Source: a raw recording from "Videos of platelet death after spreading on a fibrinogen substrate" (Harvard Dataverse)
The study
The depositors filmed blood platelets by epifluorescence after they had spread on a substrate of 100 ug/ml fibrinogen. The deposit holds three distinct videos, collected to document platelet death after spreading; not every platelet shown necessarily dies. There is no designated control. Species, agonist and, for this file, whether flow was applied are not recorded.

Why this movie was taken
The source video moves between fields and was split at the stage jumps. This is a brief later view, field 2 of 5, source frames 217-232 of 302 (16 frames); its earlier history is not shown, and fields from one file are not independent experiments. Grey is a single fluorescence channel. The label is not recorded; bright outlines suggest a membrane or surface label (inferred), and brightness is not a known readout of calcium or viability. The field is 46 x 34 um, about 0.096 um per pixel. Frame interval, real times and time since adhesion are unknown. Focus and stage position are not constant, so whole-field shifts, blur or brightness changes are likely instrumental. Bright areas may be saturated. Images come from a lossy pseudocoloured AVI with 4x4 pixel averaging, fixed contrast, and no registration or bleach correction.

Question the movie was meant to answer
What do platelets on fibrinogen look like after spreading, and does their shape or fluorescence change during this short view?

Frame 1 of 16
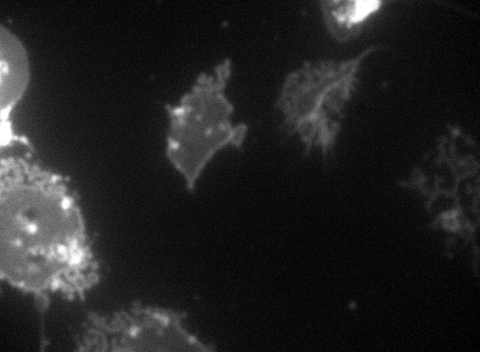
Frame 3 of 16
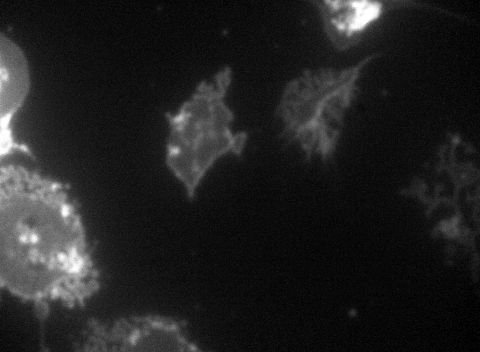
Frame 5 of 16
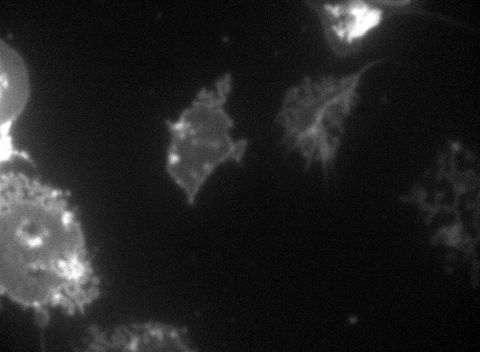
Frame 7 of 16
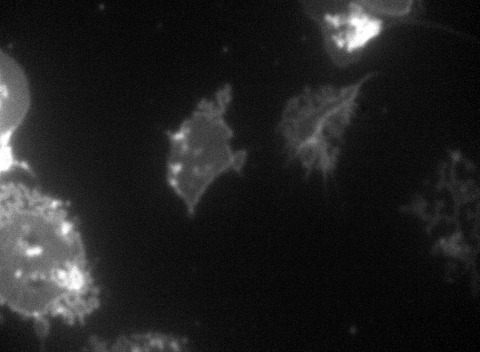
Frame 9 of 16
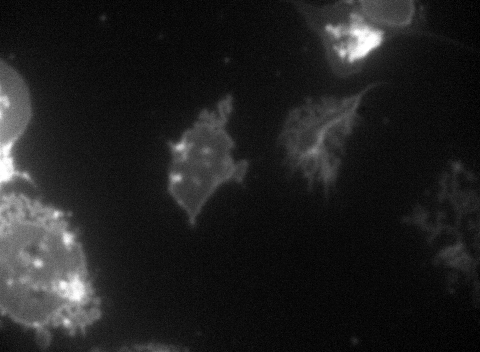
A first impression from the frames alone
Mobile labelled bodies occur only in the platelets that keep an even central body. Seen: bright bodies in the large and diamond-shaped platelets rearrange from frame to frame. The fan and the open network keep a fixed pattern, with no discrete bright body clearly moving. Inference: the cells may fall into two classes. Some still have a continuous cytoplasmic compartment in which contents move, and others are collapsed or emptied membrane held on fibrinogen. If so, internal mobility could be a label-free sign of integrity that the outline does not give. Only about two cells fall in each class and the faint cells have low contrast, so this is a pattern to test.

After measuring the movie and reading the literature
Bright specks move only in smooth platelet patches
In this field bright specks changed place in the smooth parts of spread platelets but not in a ridged one, and in one of one filmed break-up the movement ended in the frame step when the smooth sheet became lacy; whether the specks stopped or were lost, and whether the cell died, was not tested, and smooth platelets can also be still.

Two of two even-bodied platelets examined in this field contain bright bodies that change position (3.6 and 4.9 detections per frame); the single ridged fan has none in 16 frames after removal of a 91-pixel drift. Synthetic bodies at half the fan's brightness were recovered there, but at a quarter mostly missed, so only bodies like the diamond's are excluded.

The fourth cell goes against the finding as written. The open network's arms are still, but a small even patch inside it holds a spot that shifts or flickers over frames 1-7, at 5-11 times the arms' noise, and then fades. The variance test proposed by the first reader also fails: the network's normalised variance matches or exceeds the large platelet's, although noise probably contributes. The rule 'only in platelets with an even body' must be narrowed to patches of sheet.

Another video gives one history. In scippingflow_field1 one platelet is an even sheet with fluctuating contents until frame 13 and lace from frame 14. Step variability falls 76% and stays low. This is one of one conversion seen. Two of three neighbours also quieten, by about a third, and one does not, so focus or timing may explain part of the fall. The two clearest spots in the sheet were almost stationary beforehand, and fainter ones are not seen afterwards. The end of fluctuation is seen; arrest rather than loss of bodies is not shown.

Stillness is not a sign of collapse. In frames 91-102 of that video three of three measured even platelets are nearly still, two with visible bodies. A shorter frame interval could contribute. Across the five other movies, only one contains a conversion, one round platelet in scipping_field3 clearly repeats motion in an even body, and three give no clear support.

I infer that the bodies are vesicles or granules and that lace is collapsed or ruptured membrane. Label, cytosol, calcium and viability are unrecorded, so cause and death are untested, and the fan may be a folded living platelet. Fluorescence is not a label-free readout.

The record does not describe this. The nearest paper opened, PMC6591288, shows fragmentation and granule loss in dying platelets; supported lipid sheets also rupture into branches (PMC5102442). What remains is a single live conversion with an end of internal fluctuation, and a patch-level exception. Calcein plus annexin V, timed through many conversions and with linked tracks of bodies, would decide between arrest, loss and artefact.

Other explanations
1. Detection limit in faint cells. For: 0.25x bodies in the fan are mostly missed. Against: 0.5-0.8x are recovered, and a spot is found in the dim network. About 0.15.
2. Bodies lost or never labelled, rather than immobilised. For: no discrete body in the fan; the fainter moving spots of the converting cell are not seen after break-up; the fixed spot that remains was already almost stationary. Not separable from arrest here; about 0.45, and compatible with loss of contents.
3. Fan (or lace) is a different living shape, folded or thin. For: no viability measure; the fan's history is unseen. Against for lace: one abrupt conversion. About 0.35 for the fan, 0.15 for the lace.
4. Instrumental: drift, focus, gain. For: focus improves during scippingflow_field1 frames 1-13, and two of three neighbours also quieten. Against: cells in the same frame differ; the fall is 76% against about a third; only one cell becomes lacy. Less than 0.05 for main field contrast, about 0.15 for part of the drop in the conversion.
5. Bodies lie above or below the cell. Widefield cannot exclude it; about 0.15.

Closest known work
Nearest: PMC6591288 (opened in passages): calpain-dependent platelet death with fragmentation, microvesicles and loss of alpha granules. Same: dying platelets fragment and lose contents. Differs: immune complexes, isolated platelets studied by electron microscopy and flow cytometry; no tracking of bodies in a spread platelet in the passages read. Left as new: one live conversion of a spread sheet into lace with loss of fluctuation, and a residual patch with a changing spot.
PMC6012506 (opened in passages): live ballooning, procoagulant spreading and microvesiculation on collagen. Differs: substrate; no lace or body arrest in the passages read.
PMC5459805 (opened in passages): ballooning; washed platelets do not balloon on fibrinogen contact alone. Differs: balloons, no body mobility in the passages read.
PMC5102442 (opened in passages): floral and fractal rupture of supported lipid double bilayers at pinning sites. Same: a supported sheet breaking into a branched pattern. Differs: pure lipid.
PMC6458150 (opened in passages): label-free intracellular motion, with a burst in UV-induced death. Differs: nucleated cells; a burst rather than an end of motion.

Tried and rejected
Whole-cell normalised variance, the first reader's proposed test, does not separate the classes: network median CV 0.076 lies between large 0.059 and diamond 0.097, and the 15% step metric gives network 0.121 against diamond 0.126 and large 0.074, fan 0.015. By the reader's own refutation rule the network matches the large platelet. Noise in the dim network probably inflates it (inference), so localisation was used. Dim cells in scipping_field1 and scippingflow_field3 were rejected for that metric for the same reason. Maps from scippingflow_field1 frames 71-86 and scipping_field1 196-211 show edge artefacts. scippingflow_field3 late frames are spoilt by a passing object and a focus or stage change. Disappearance of bodies at scippingflow_field1 frames 109-111 was not read as biology: all cells and the field mean (30.0 to 22.2) change together. RAW DATA HANDLING: the main movie is not frame-averaged; 4x4 pixel averaging and lossy compression blur small or weak bodies but treat all cells alike, so they could hide weak motion in fan or lace, not create the strong bodies. Widefield projection prevents saying whether bodies are inside. The 16-frame excerpt hides how fan and network arose.

